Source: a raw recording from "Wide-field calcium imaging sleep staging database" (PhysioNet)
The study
A collection of GCaMP recordings from 12 mice, made at 16.81 Hz and scored by the authors in 10 s epochs as wake, NREM sleep, REM sleep or artefact. The name indicates that it was assembled for sleep staging from wide-field calcium images.

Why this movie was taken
It is one recording of many, from mouse Ms8. This minute was picked to include a change of state if there was one, not for what it shows. The authors scored 0-30 s as NREM and 30-60 s as REM. The single view covers the whole dorsal cortex, front apparently up, with black outside the brain. Grey level is the processed GCaMP calcium signal: mid-grey is baseline, white +3.0%, black -3.0%, with one contrast throughout. There are 504 frames over 60 s, each the mean of 2 camera frames, enlarged 4-fold. Scale is not recorded. Single cells are not resolved. The whole-brain mean seems to have been removed, so activity shared by all regions is hidden and regions can look opposed. The GCaMP type and mouse line are not given.

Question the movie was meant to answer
Does the pattern of cortical calcium signal across space and time differ between the epochs scored as different states, and if so, how?

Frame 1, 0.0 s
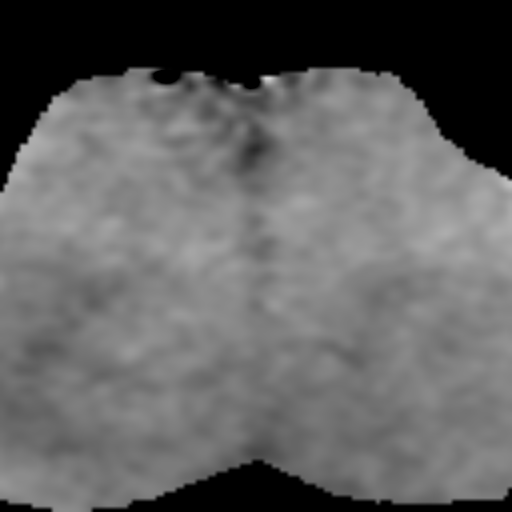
The dorsal cortex of a mouse lies here as two mirror-image hemispheres: motor areas toward the front, somatosensory areas at the middle and sides, retrosplenial cortex along the posterior midline, and visual areas behind. GCaMP brightens when calcium enters active cells, so each patch sums the activity of many cells and their processes, probably mostly neurons in upper layers. Callosal fibres link the hemispheres, while thalamic and brainstem inputs set the mode of firing. In NREM sleep, cortical neurons generally alternate between shared firing and silence, producing slow waves that spread across areas. In REM sleep, cholinergic drive normally suppresses much of this alternation, and regions can become active differently. The recording asks whether the scored switch at 30 s changes these patterns.

At this instant, scored NREM, the cortex is near baseline: anterior and central areas sit slightly above the posterior-lateral areas on both sides, without a strong regional wave. This could be a lull between waves, but a wave shared by the whole cortex would be hidden by removal of the mean. The deep dip on the frontal midline lies where large veins run, so blood or motion may contribute as well as neurons. One frame cannot reveal rhythm.

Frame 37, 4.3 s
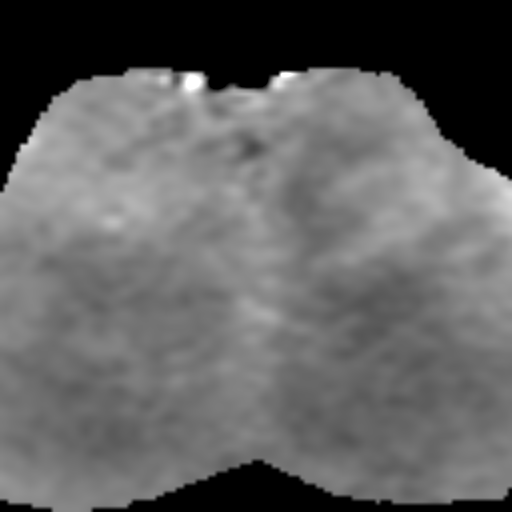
The sleeping cortex, still scored NREM, moves from near-uniform activity to a front-to-back division shared by both hemispheres. By 1.4 s calcium is relatively higher in anterolateral motor and somatosensory areas and lower in parietal and posterior somatosensory areas. The contrast loosens from 2.9 s, and by 3.3 s medial frontal cortex has dropped below baseline, more deeply in one hemisphere, while visual cortex is near or slightly above it. The division returns abruptly by 3.6 s, with the low zone reaching visual cortex by 4.3 s. Such waxing and waning over a second or two would fit regions entering active and silent phases at different moments, with callosal and shared thalamic input probably keeping the sides aligned. Because the mean is removed, the posterior areas may simply be less active than the front rather than silent.

The match is imperfect: a medial frontal patch sits lower in one hemisphere than its counterpart in the other. Local circuits could do this, but the same spot stands apart from its surroundings in other recordings of this mouse, so a fixed property of the tissue or window may contribute. The midline turns from low to slightly high; retrosplenial activity could contribute, but a change in venous blood or motion is equally plausible along the sinus.

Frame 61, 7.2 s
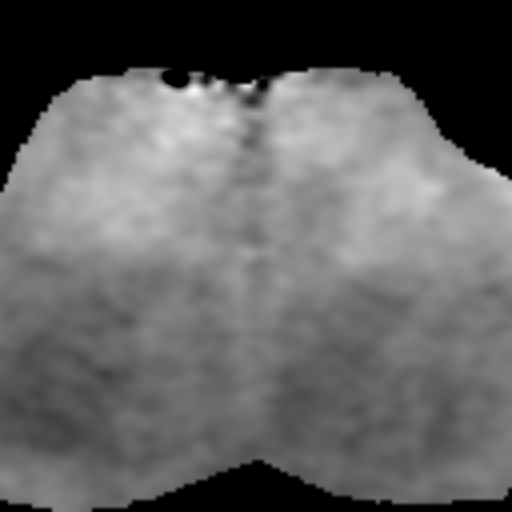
The sleeping frontal cortex, still scored NREM, joins the anterolateral areas in a high-calcium phase, giving the clearest front-to-back division so far. The contrast first relaxes at 4.8 s. By 5.7 s the low zone has become concentrated in posterior-lateral, probably visual, cortex, while a sensorimotor band stays high on both sides. The medial frontal patch in one hemisphere remains low until 6.2 s, then largely recovers by 6.7 s as both frontal areas rise, peaking by 7.2 s.

This order suggests that the active phase reaches anterolateral cortex before medial frontal cortex, perhaps by corticocortical spread. Staggered thalamic drive could produce the same order, and one such sequence cannot establish a travelling wave. The posterior low may partly reflect subtraction of a mean raised by the front. The frontal midline is darkest near 5.4 s and eases as the frontal areas rise, so it partly follows its neighbours; because it stays well below them throughout, venous blood or motion probably adds to it.

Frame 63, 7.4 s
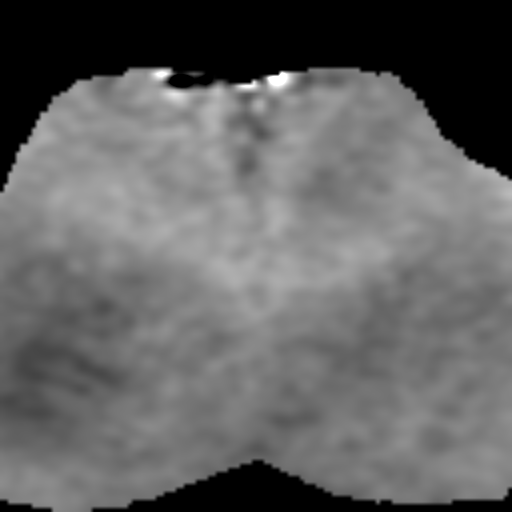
The frontal active phase fades within about 0.2 s, and the front-to-back division loosens. Calcium in both frontal areas and the anterolateral sensorimotor band falls toward baseline, already weaker at 7.3 s. By 7.4 s the highest activity includes medial cortex on both sides of the midline, probably medial motor and trunk or hindlimb somatosensory areas, where it was near baseline before. This fits regions entering and leaving the active phase at different moments, although a travelling wave is not proven. GCaMP usually clears over a few hundred milliseconds, so subtraction of a rising shared mean may sharpen the fall.

The hemispheres now differ: posterior cortex recovers medially and over much of one side, while the opposite posterior-lateral, probably visual, area stays low. The medial frontal patch is low again, so its recovery was brief. The front rim flips between extremes, suggesting motion or an edge effect there.

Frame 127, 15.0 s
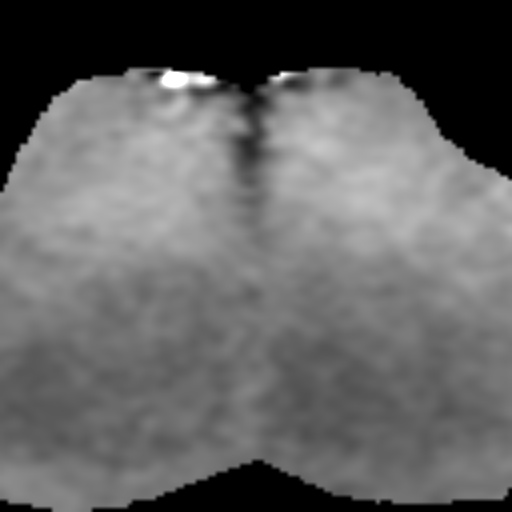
The sleeping cortex, still scored NREM, passes through several regional patterns and returns to a front-to-back division, now broader and more symmetric than at 7.2 s. The one-sided posterior low is largely gone by 8.7 s. At 9.9 s medial sensorimotor cortex is relatively high, but by 11.2 s the high zone lies in lateral, probably barrel and neighbouring, cortex on both sides, so activity does not simply seesaw between front and back. At 11.9 s both frontal areas then flare to nearly 1% above baseline while visual cortex falls, and the flare halves within about a quarter of a second. After a flatter spell from 12.5 s, anterolateral areas are high at 13.8 s; by 15.0 s medial frontal cortex has joined them, while parietal and visual areas are low.

This looks like the earlier lateral-then-medial order, but the final rise is shared: frontal, anterolateral and medial motor cortex all climb together between 14.8 and 15.0 s. Recurring NREM active phases recruited by common thalamic or corticocortical input would fit, without needing a fixed starting place. The medial frontal patch, low at 9.9 and 11.2 s, joins at 11.9 and 15.0 s, so it can take part in the frontal phase. The frontal midline dips whether neighbouring cortex is low (11.2 s) or high (15.0 s), favouring an added blood or motion signal.

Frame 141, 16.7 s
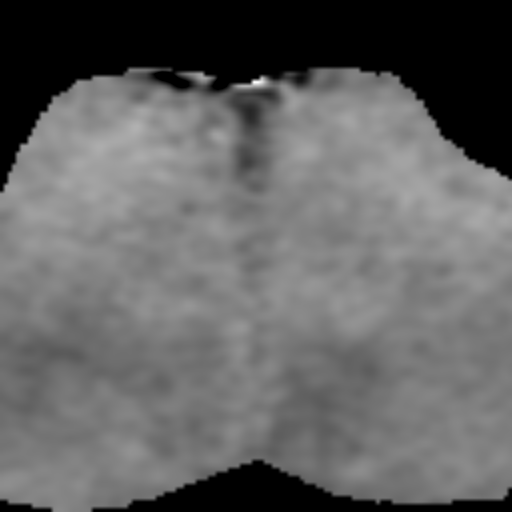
The sleeping cortex, still scored NREM, holds its frontal active phase for over a second and then lets it go in steps. Both frontal areas weaken slightly at 15.2 s, reach their highest, about 1.2% above baseline, by 15.7 s while parietal and visual cortex are low, and stay raised until 16.4 s. Medial sensorimotor cortex falls toward baseline from 15.9 s, leaving the high zone in frontal and anterolateral areas. Frontal calcium then halves again within about a quarter of a second, so by 16.7 s the division is weak, though anterolateral cortex is still about 0.5% high; this ending is more gradual than the one at 7.4 s.

A contrast this long outlasts a typical single slow wave, so it probably reflects several waves favouring the front or a slower shift in regional excitability; hidden shared activity prevents a choice. Recovery is uneven: parietal cortex moves back toward baseline, but low patches remain posterolaterally in one hemisphere and nearer the midline in the other, so callosal coupling does not make them leave the low phase together. The frontal midline stays low as the neighbouring cortex fades, again fitting a vascular or motion source.

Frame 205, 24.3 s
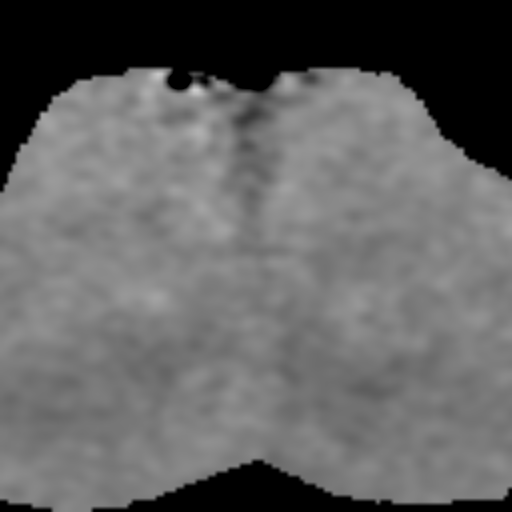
The sleeping cortex, still scored NREM, enters one more strong anterolateral phase before its regional contrast weakens. The lull at 16.7 s lasts under half a second: anterolateral areas rise from about 17.0 s and reach about 1% above baseline on both sides at 17.4 s, as high as in any earlier phase, while parietal and visual cortex fall. By 18.0 s they are only modestly high. By 19.2 s medial sensorimotor and parietal cortex sit low while anterolateral and posterior, probably visual, areas are slightly higher, so visual cortex can part company with its parietal neighbour. After a flatter moment at 20.5 s, the front-high, posterolateral-low division returns at 21.8 s, then fades to a faint posterior low at 24.3 s.

Beneath these swings the balance shifts more slowly. Cortex over and beside the retrosplenial midline, clearly low until about 18 s, stays closer to baseline afterwards, while anterolateral cortex settles lower. In other mice a pattern of high posterior and low sensorimotor activity becomes commoner over the 20 s before REM [PMC9653484], so this may be an early step in that direction; slow blood-volume drift could look the same. The weaker contrast could also mean waves shared so evenly that removing the mean hides them. The frontal midline low nearly clears at 20.5-21.8 s and returns by 23.0 s, as a vascular or motion source would allow.

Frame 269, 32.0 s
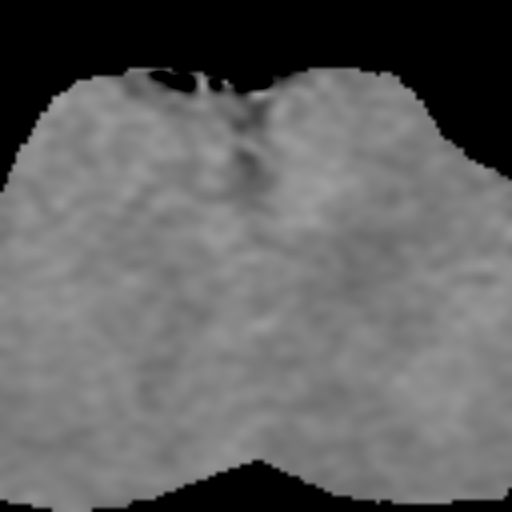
The sleeping cortex crosses the scored NREM-to-REM boundary at 30 s with its sensorimotor areas already relatively quiet. Medial motor and somatosensory calcium steps down at about 26 s, most clearly in one hemisphere. In the same second and a half, to 27.4 s, frontal cortex repeatedly drops to baseline or just below while lateral visual cortex rises to about 0.5%, mostly on one side, with brief front-high moments between (26.8 s). By 28.1 s frontal and anterolateral areas are high again on both sides, and until 29.9 s the low zone covers medial sensorimotor and parietal cortex, its depth changing within tenths of a second. It briefly takes in visual cortex at 30.1 s. Regional contrast is weak by 30.6 s and again at 32.0 s, but somatosensory cortex of one hemisphere is still about 0.4% low then.

The sensorimotor step therefore precedes the scored switch and outlasts the flattening. In other mice the posterior-high, sensorimotor-low pattern builds up gradually before REM [PMC9653484], which would fit, but 10 s scoring cannot time the switch. The flattening itself need not be cholinergic REM drive, because NREM also flattened at 12.5 and 20.5 s. A midline strip over retrosplenial cortex is slightly high from about 29 s; retrosplenial activity or blood in the overlying sinus could produce it.

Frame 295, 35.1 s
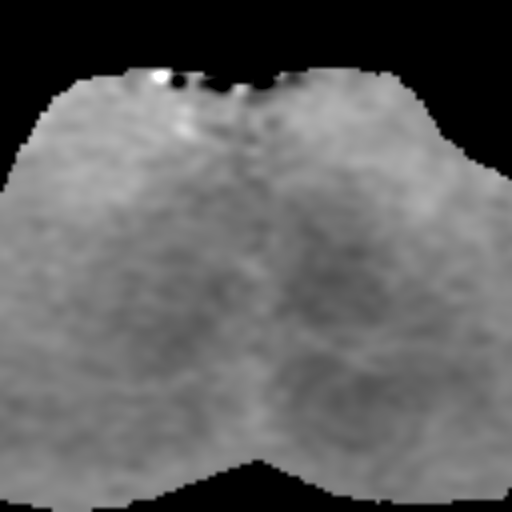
The cortex, now scored REM, keeps alternating between regions, so the flattening at 32.0 s was not a lasting evening-out of activity by cholinergic drive. By 32.4 s somatosensory cortex is low on both sides, deeper in one hemisphere, while probable visual cortex is slightly high. This contrast fades through 33.0-33.5 s. Medial frontal cortex then rises, most clearly on one side at 34.6 s. By 35.1 s the high zone lies in anterolateral cortex of both hemispheres, and the low zone has broadened over medial sensorimotor and parietal cortex, reaching medial visual cortex mainly on one side.

Medial frontal before anterolateral reverses the order seen earlier, perhaps because activity starts from a different site; separate regional events sampled half a second apart could look the same. The front-to-back division resembles the NREM ones, so it does not by itself distinguish REM. The posterior midline stays near or slightly above baseline between the low areas, as relatively spared retrosplenial activity or sinus blood would allow.

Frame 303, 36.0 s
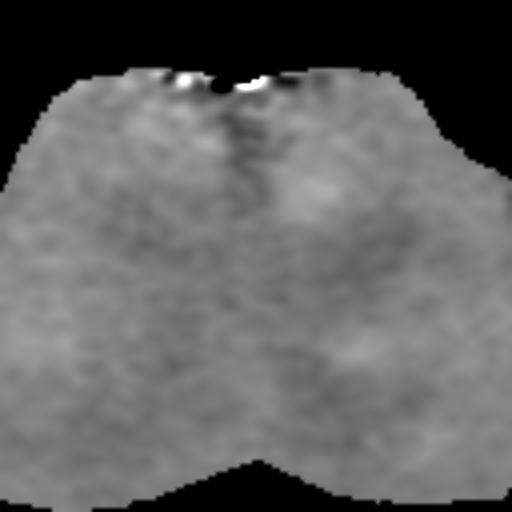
The frontal active phase ends, and a small area of medial motor cortex then becomes active in one hemisphere, still within scored REM. Anterolateral calcium falls and medial sensorimotor and parietal cortex recover toward baseline, mostly by 35.4 s, leaving weak residual lows. From 35.9 s a patch beside the frontal midline rises, and by 36.0 s it is broader and extends further laterally, with no clear match across the midline.

Its gradual enlargement over neighbouring views favours local recruitment over noise, probably by intracortical or thalamic input too weak or selective to engage the opposite side through the callosum. Fainter highs in parietal cortex on the same side and lateral cortex on the other suggest several local events, but the parietal one lies near a streak already present at 35.1 s, so a vessel may contribute. Focal activity could suit REM, yet NREM also showed one-sided patches. The adjacent midline low again looks vascular or motion-related.

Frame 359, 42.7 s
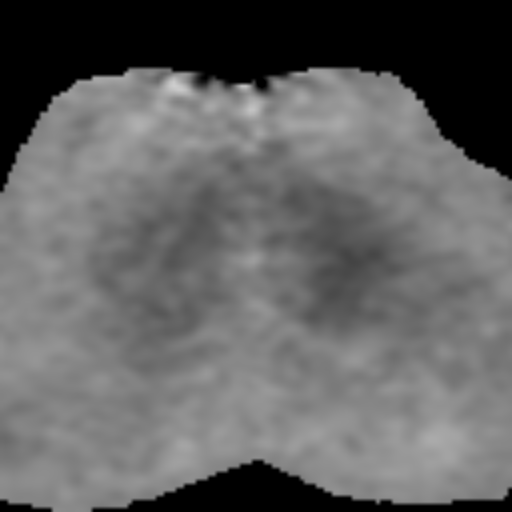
The sensorimotor cortex of both hemispheres drops into a shared low phase, its deepest so far. Before that, the one-sided motor patch does not simply vanish: it peaks near 1% at 36.1 s, shifts forward and laterally, and merges into a high phase shared by both frontal areas by 36.7 s, gone by 37.1 s. Local recruitment may have seeded this wider phase or only preceded it. Frontal areas are high again on both sides at 38.3 s while parietal and medial visual cortex are low; this division shrinks by 39.4 s and recurs weakly at 40.0 s. Around 41.0 s the low lies in visual cortex of both hemispheres, deeper on one side, and it clears by 42.1 s. By 42.7 s medial motor and somatosensory cortex are low instead, deeper in one hemisphere, while visual cortex sits slightly above baseline.

Reduced thalamic or neuromodulatory drive to sensorimotor cortex, or rising activity elsewhere that lifts the subtracted mean, could produce this. Retrosplenial midline cortex, slightly high earlier, steps up to about 0.3% from 41 s and holds there. Other mouse imaging reports high retrosplenial and low motor activity in REM [PMC9653484], though sinus blood remains possible. Shallower sensorimotor lows at 29.5 and 32.4 s straddle the scored boundary, so the pattern is not exclusive to REM.

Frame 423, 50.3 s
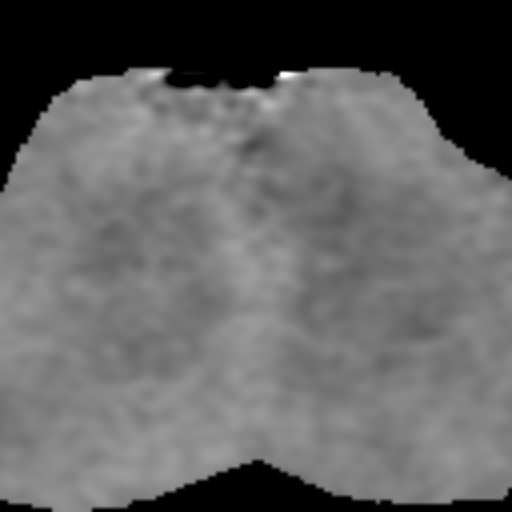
The cortex, still scored REM, settles into a more lasting arrangement: sensorimotor areas relatively quiet on both sides, with retrosplenial cortex staying higher behind and between them. The sensorimotor low weakens by 44.0 s, shrinks mainly to medial motor cortex at 46.5 s, deepens again at 47.8 s, more so in the same hemisphere as before, and fades by 50.3 s. The posterior midline holds at roughly 0.3-0.4% throughout. Its forward extension between the sensorimotor areas comes and goes instead, standing out at 45.2-46.2 s and again from 49.0 s.

The posterior band persists while the lateral low waxes and fades, so subtraction of the mean alone does not easily explain it. Sustained retrosplenial activity, the dominant regional feature of REM in other mouse calcium imaging [PMC9653484], fits. Cortex beside the sinus is also raised in one hemisphere, but near baseline in the other, so the signal is not only the vessel. Yet the band still follows the sinus, and blood volume rises strongly in mouse REM [PMC7758068], so imperfect blood correction could contribute. Similar but weaker strips appeared in NREM, which makes its persistence, rather than its presence, the possible REM difference.

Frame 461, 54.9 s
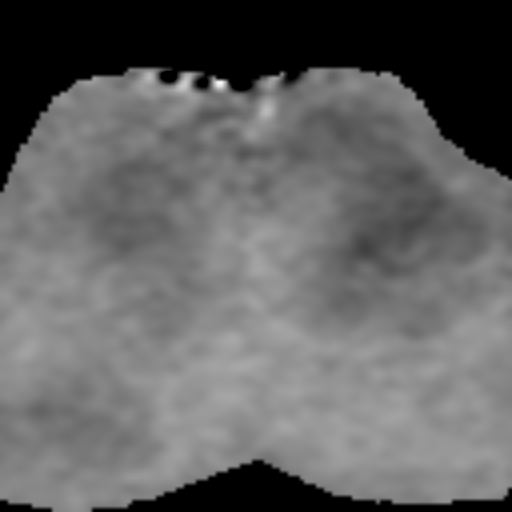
The cortex, still scored REM, reverses the front-to-back division seen in NREM: anterolateral motor and somatosensory areas are now relatively quiet, and posterior cortex relatively active. The older sensorimotor lows persist weakly to 51.9 s and nearly flatten by 52.6 s, with the midline band still high between them. Anterolateral cortex meanwhile sinks gradually from about 51 s, and distinct lows stand out further forward and laterally by 53.3 s. They are deepest, by 54.9 s, in the hemisphere that was already lower at 50.3 s. Posterior cortex joins late: retrosplenial cortex beside the midline, near baseline on that same side at 53.6 s, climbs to about 0.6% by 54.8 s, with parietal and medial visual cortex above baseline too. Probable lateral visual cortex of the opposite hemisphere stays low, so the shift is not fully shared.

The anterior decline thus begins before the posterior rise, so mean subtraction from the posterior high cannot be its only cause. REM-related drive to retrosplenial and visual networks fits, and other mice show posterior-high, sensorimotor-low activity in REM [PMC9653484]. The posterior high now spreads well beyond the sinus, so sinus blood alone cannot explain it, although wider blood-volume change could. No earlier view showed this reversal so clearly, making it a candidate REM difference, but from one bout.

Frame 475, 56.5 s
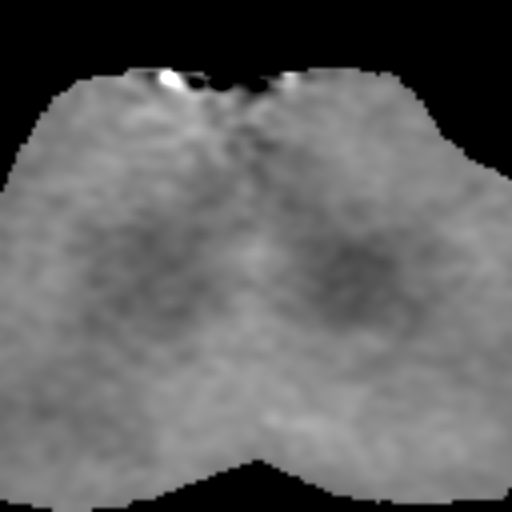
The low phase shifts from anterolateral cortex back into sensorimotor cortex on both sides, while posterior cortex stays active. The anterolateral lows are deepest at about 55.0 s, with visual and retrosplenial cortex high. By 55.5 s frontal areas are back near baseline and the low has moved backward and medially. It keeps deepening through 56.5 s in medial somatosensory and adjoining motor cortex, to nearly 1% below baseline in the hemisphere that was lower before. Retrosplenial cortex beside the midline dips only briefly near 55.7 s and otherwise holds at about 0.4-0.6%, so what proves brief is the frontal part of the reversal, not the posterior high.

Somatosensory calcium falls as anterolateral calcium recovers, which suggests a low phase passing between connected areas, with callosal or shared thalamic input probably keeping the sides in step; frontal recovery alongside a separate sensorimotor decline could look similar. High retrosplenial and visual activity beside quiet sensorimotor cortex is the pattern reported to dominate REM in other mice [PMC9653484]. Here the active posterior cortex extends well beside the sinus, although blood volume in the tissue remains an alternative.

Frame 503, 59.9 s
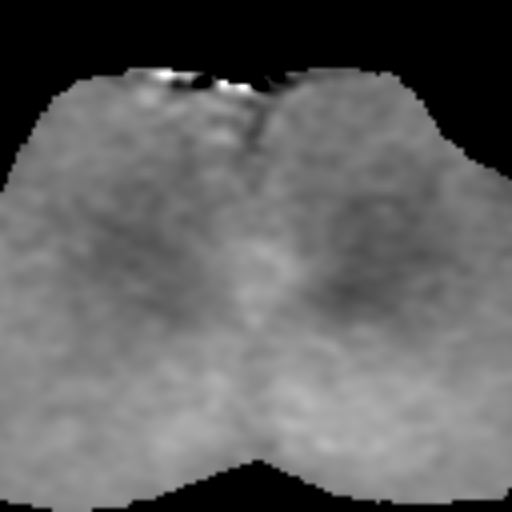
The sleeping cortex, still scored REM, ends the minute with sensorimotor areas held low while midline and posterior cortex stay relatively active. The low deepens on both sides to 58.2 s, to about 1% below baseline, spreads laterally in the hemisphere that was already lower, eases by 59.3 s and partly deepens again by 59.9 s. Visual cortex rises further, and by 58.2 s the posterolateral low in the other hemisphere has recovered, so the posterior high now spans both sides. From 58.6 s the midline high between the sensorimotor areas broadens. Anterolateral cortex slips below baseline again by 59 s, so the full front-to-back reversal is restored.

At 59.9 s the posterior midline is lower than the cortex flanking it, so sinus blood alone does not explain this high. Retrosplenial and visual drive fits, though tissue blood volume and mean subtraction could contribute. Across this minute, NREM favoured frontal phases and later REM a sensorimotor low with a posterior-midline high, but the change was gradual, the two overlap, and one transition cannot establish a general difference.

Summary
The dorsal cortex works as linked regions whose relative activity shifts within a second or less, usually in both hemispheres together. Callosal fibres and shared thalamic input probably keep the sides aligned, and sleep-state neuromodulators probably set which regions are favoured. In scored NREM, motor and anterolateral somatosensory areas enter repeated high phases while parietal and visual areas are relatively low (about 7.2, 11.9, 15.0-16.5, 17.4 s), separated by flatter moments. From about 18 s a slower shift lies beneath these swings: retrosplenial cortex becomes less low and anterolateral cortex less high. At about 26 s sensorimotor cortex steps down, first and most in one hemisphere, four seconds before the scored switch.

In scored REM, brief front-high phases continue at first (35.1, 36.7, 38.3 s), one of them following a one-sided motor event at 36.0 s. From 41-42 s retrosplenial cortex is steadily high and a sensorimotor low recurs in both hemispheres. From about 54 s the high spreads into visual and flanking retrosplenial cortex and stays to the end, while frontal areas dip, recover and dip again. Because the whole-brain mean was removed, these are differences between regions; slow waves shared by all cortex stay hidden.

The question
This movie answers the question partly. NREM favoured frontal and anterolateral over posterior cortex (7.2, 15.0 s); later REM favoured retrosplenial and visual over sensorimotor cortex (49.0, 54.9, 59.9 s). The change is gradual, starting before 30 s and completing after 50 s, with no abrupt step at the scored boundary. Faster regional swings (about 0.5-3.5 Hz) and the match between hemispheres changed little, so the movie shows a difference in where activity sits more than in its visible rhythm. Another NREM-to-REM recording of this mouse shifted similarly in its first 10 s of REM, then changed to a medial frontal high; in a further one the posterior-high layout outlasted scored REM into NREM and wake. The layout is therefore neither constant in REM nor unique to it. Slow drift and blood volume also remain possible causes.

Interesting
First, the REM-like layout was built in steps (about 18, 26, 41 and 54 s) that began before the scored switch. Other mice show a posterior-high, sensorimotor-low pattern becoming commoner over the 20 s before REM [PMC9653484]. Cortical areas may change state at different times. I am confident that the shift began early, but only moderately that it is neuronal; align many transitions to simultaneous EEG and EMG, with the mean retained.

Second, retrosplenial and then visual cortex became relatively active late in REM, with the high flanking the sinus at 59.9 s. This fits retrosplenial and visual drive, but blood volume also rises strongly in mouse REM [PMC7758068]. Test with retrosplenial electrodes, a calcium-insensitive fluorophore and haemoglobin imaging.

Third, the sensorimotor low was repeatedly deeper in the same hemisphere (29.5, 42.7, 54.9, 59.9 s). The same side was also lower through wake and NREM in another recording of this mouse, which points toward a fixed anatomical or optical inequality rather than a feature of REM, although unequal thalamic or callosal drive is not excluded. Check it in other mice and with a calcium-insensitive signal.

